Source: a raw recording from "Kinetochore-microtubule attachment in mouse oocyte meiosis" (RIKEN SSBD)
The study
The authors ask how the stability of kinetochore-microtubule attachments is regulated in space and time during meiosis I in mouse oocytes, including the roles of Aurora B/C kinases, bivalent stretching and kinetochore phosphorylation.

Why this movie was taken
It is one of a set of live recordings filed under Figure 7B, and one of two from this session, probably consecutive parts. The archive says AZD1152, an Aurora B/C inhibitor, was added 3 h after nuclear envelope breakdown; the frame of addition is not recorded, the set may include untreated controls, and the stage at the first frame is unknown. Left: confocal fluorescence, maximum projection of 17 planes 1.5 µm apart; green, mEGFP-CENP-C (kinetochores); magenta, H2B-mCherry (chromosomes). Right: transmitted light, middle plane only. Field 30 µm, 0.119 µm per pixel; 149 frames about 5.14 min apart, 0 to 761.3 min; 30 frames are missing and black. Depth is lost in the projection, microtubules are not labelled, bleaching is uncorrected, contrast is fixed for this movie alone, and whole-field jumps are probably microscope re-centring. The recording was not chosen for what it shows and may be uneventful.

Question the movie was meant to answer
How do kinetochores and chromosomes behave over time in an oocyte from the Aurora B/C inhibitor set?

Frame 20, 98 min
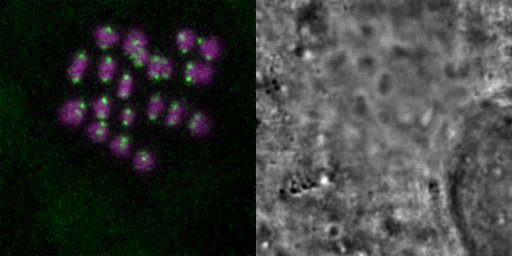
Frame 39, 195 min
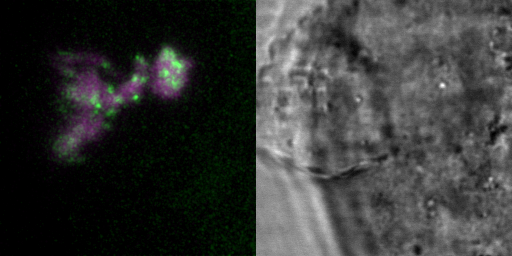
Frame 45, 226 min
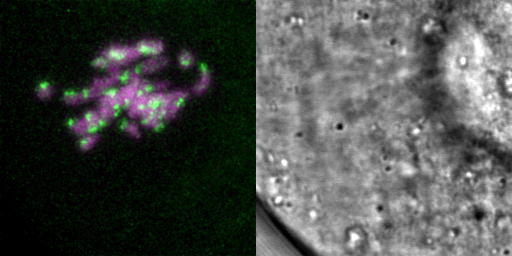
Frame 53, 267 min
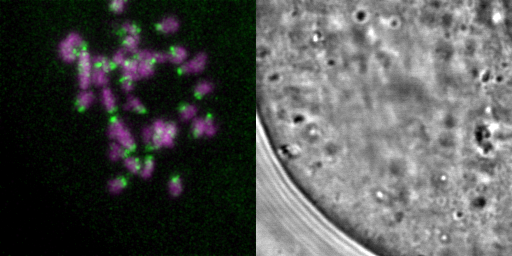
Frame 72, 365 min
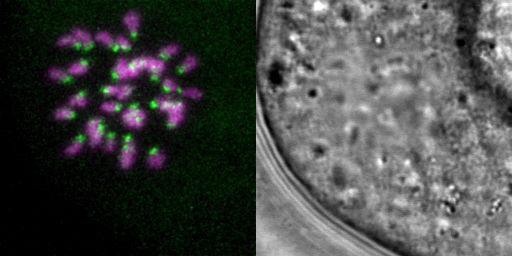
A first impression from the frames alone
Homologues probably come apart, but the polar body is retracted around a chromatin bridge and all chromosomes return to one cytoplasm. Seen: the chromosomes are drawn into a streak across a lobe about 20 µm wide. A strand carrying CENP-C still crosses the constriction at 195 min. The fold is gone by 201 min, the cortex is smooth by 211 min, and the chromosomes then scatter as one set. By 262-267 min many bodies carry CENP-C at one end only. Inference: arm cohesion was largely released although the division failed, so cohesin cleavage was uncoupled from partitioning. Known from other work: losing Aurora B/C together gives retracted polar bodies, which would fit. However, treatment is unconfirmed, and chromatin trapped in the cleavage plane could alone make the furrow regress.

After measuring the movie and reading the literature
Egg's first division fails after most pairs separate
In one mouse egg the first polar body began to form, but chromosomes stayed strung across the neck, the bulge sank back within about half an hour, and the 20 or so chromosome pairs, most of them now separated, ended up together in one undivided cell.

The tests that would settle cause and mechanism (REC8 staining, cutting the strand, recorded treatment, z-stacks) cannot be run here. What follows is one oocyte.

In mouse meiosis I, arm cohesin is cut, homologues part, and one set leaves in a polar body. This oocyte starts the last step and reverses it. To 159 min it holds about 20 bivalents. A lobe about 20 µm wide forms at frames 34-38, with chromatin inside and at its base joined by a strand carrying CENP-C through frame 39. At frame 40 a cone is left, by frames 42-43 the cortex is smooth in the imaged plane, and the chromosomes scatter as one set. The observation holds.

One-ended CENP-C cannot show that homologues parted, since L16 bivalents look the same. Relative DNA content can: a single body carries 0.052 of the H2B in view before and 0.0265 after, equivalent to 19 and 38 bodies; 36 when frames touching the edge are dropped; 35-39 in all twelve settings. Bivalents in L3 and L16 give 19-21. Against a complete split, 23 of 88 detections are not small, direct counts do not double and CENP-C spots rise only from about 40 to about 60. So most homologues separated; some pairs may not have.

Could processing make this? Maximum projection hides overlaps and depth gaps, so it can understate the number of bodies and hide a clean gap; it does not readily halve the content of isolated bodies, and side-on bivalents in frames 1-8 match later views. The streak at frames 34-35 is partly motion blur. Black frames hide two time points.

Other movies: the full sequence repeats in 0 of 3. L3 separates by 12.5 µm and keeps its polar body. L19 loses a bulge too but from a clumped state. L16 is uninformative. This is too few to link bridge and retraction.

Cause is untested. Aurora B/C inhibition is likely: oocytes without Aurora B/C activity, and those in AZD1152, are reported to retract polar bodies, with univalents in the kinase-dead case. L3 under the same label divided cleanly, and untreated juvenile oocytes retract 16.6% of polar bodies, so trapped chromatin alone remains possible. Homologue release without partition follows whenever cytokinesis fails after anaphase onset (established knowledge). The source paper could not be opened; its abstract does not mention this. Real, but already known.

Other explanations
Causes:
1. Trapped chromatin reverses the furrow without the inhibitor, about 25%. For: strand through frames 37-39; untreated juvenile oocytes have 92.2% lagging and 16.6% polar body retraction. Against: nothing decisive; it may also be the route by which the drug acts.
2. Light damage or another handling effect, about 10%. Against: L3, same interval, divided.
Readings of the pixels:
3. Bivalents mostly unseparated, one-ended CENP-C being orientation, about 6%. For: L16 bivalents look one-ended; direct counts do not double. Against: halved H2B per body in all 12 settings and in edge-free frames, while L3 and L16 bivalents stay at 19-21 equivalents.
4. A half-set or second polar body outside the volume, about 5%. Against: bodies in view amount to 35-39 of the small size; a half-set would give about 20. L3's extruded set was tried as a reference and dropped: edge-free it gives 7 detections at 0.070, clustered and unusable.
5. Segmentation or display artefact, about 3%. Against: threshold, gamma and solidity settings agree.

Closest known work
Nearest: PMC3937256 (opened). Kinase-dead Aurora C oocytes, lacking Aurora B and C activity, begin to extrude polar bodies then retract them; about 95% fail, with misaligned univalents and, citing earlier work, 100% polyploidy; ZM447439 and AZD1152 are said to resemble this. Same: species, division, outcome. Differs: mutant rather than drug at 3 h, 20 min frames, no kinetochore label. Left as new: only a 5 min kinetochore-labelled view of one oocyte with a chromatin strand in the neck, and an H2B estimate of separation.
PMC4534787 (opened): review reporting premature chromosome segregation, failed cytokinesis and polyploid oocytes in kinase-dead Aurora C, partly reproduced by AZD1152. Same kind of result.
PMC13192740 (opened in passages): lagging in 92.2% and polar body retraction in 16.6% of untreated juvenile oocytes. Same event, no inhibitor.
PMC11461192 (opened in passages): Aurora knockouts, Aurora C alone can support extrusion. Background.
PMC2995614 and PMC2912346: not available, not used.

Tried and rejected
Absolute H2B and total CENP-C counts as chromosome number: brightness changes and spots merge. One-ended CENP-C as evidence of separation: L16 bivalents show it. Direct watershed counts: overlap hides bodies (20-28 before, mostly 22-33 after). L3's extruded set as a univalent reference: too clustered. Streak at frames 34-35 as ordered anaphase: partly motion blur. Comparison by treatment: not recorded.

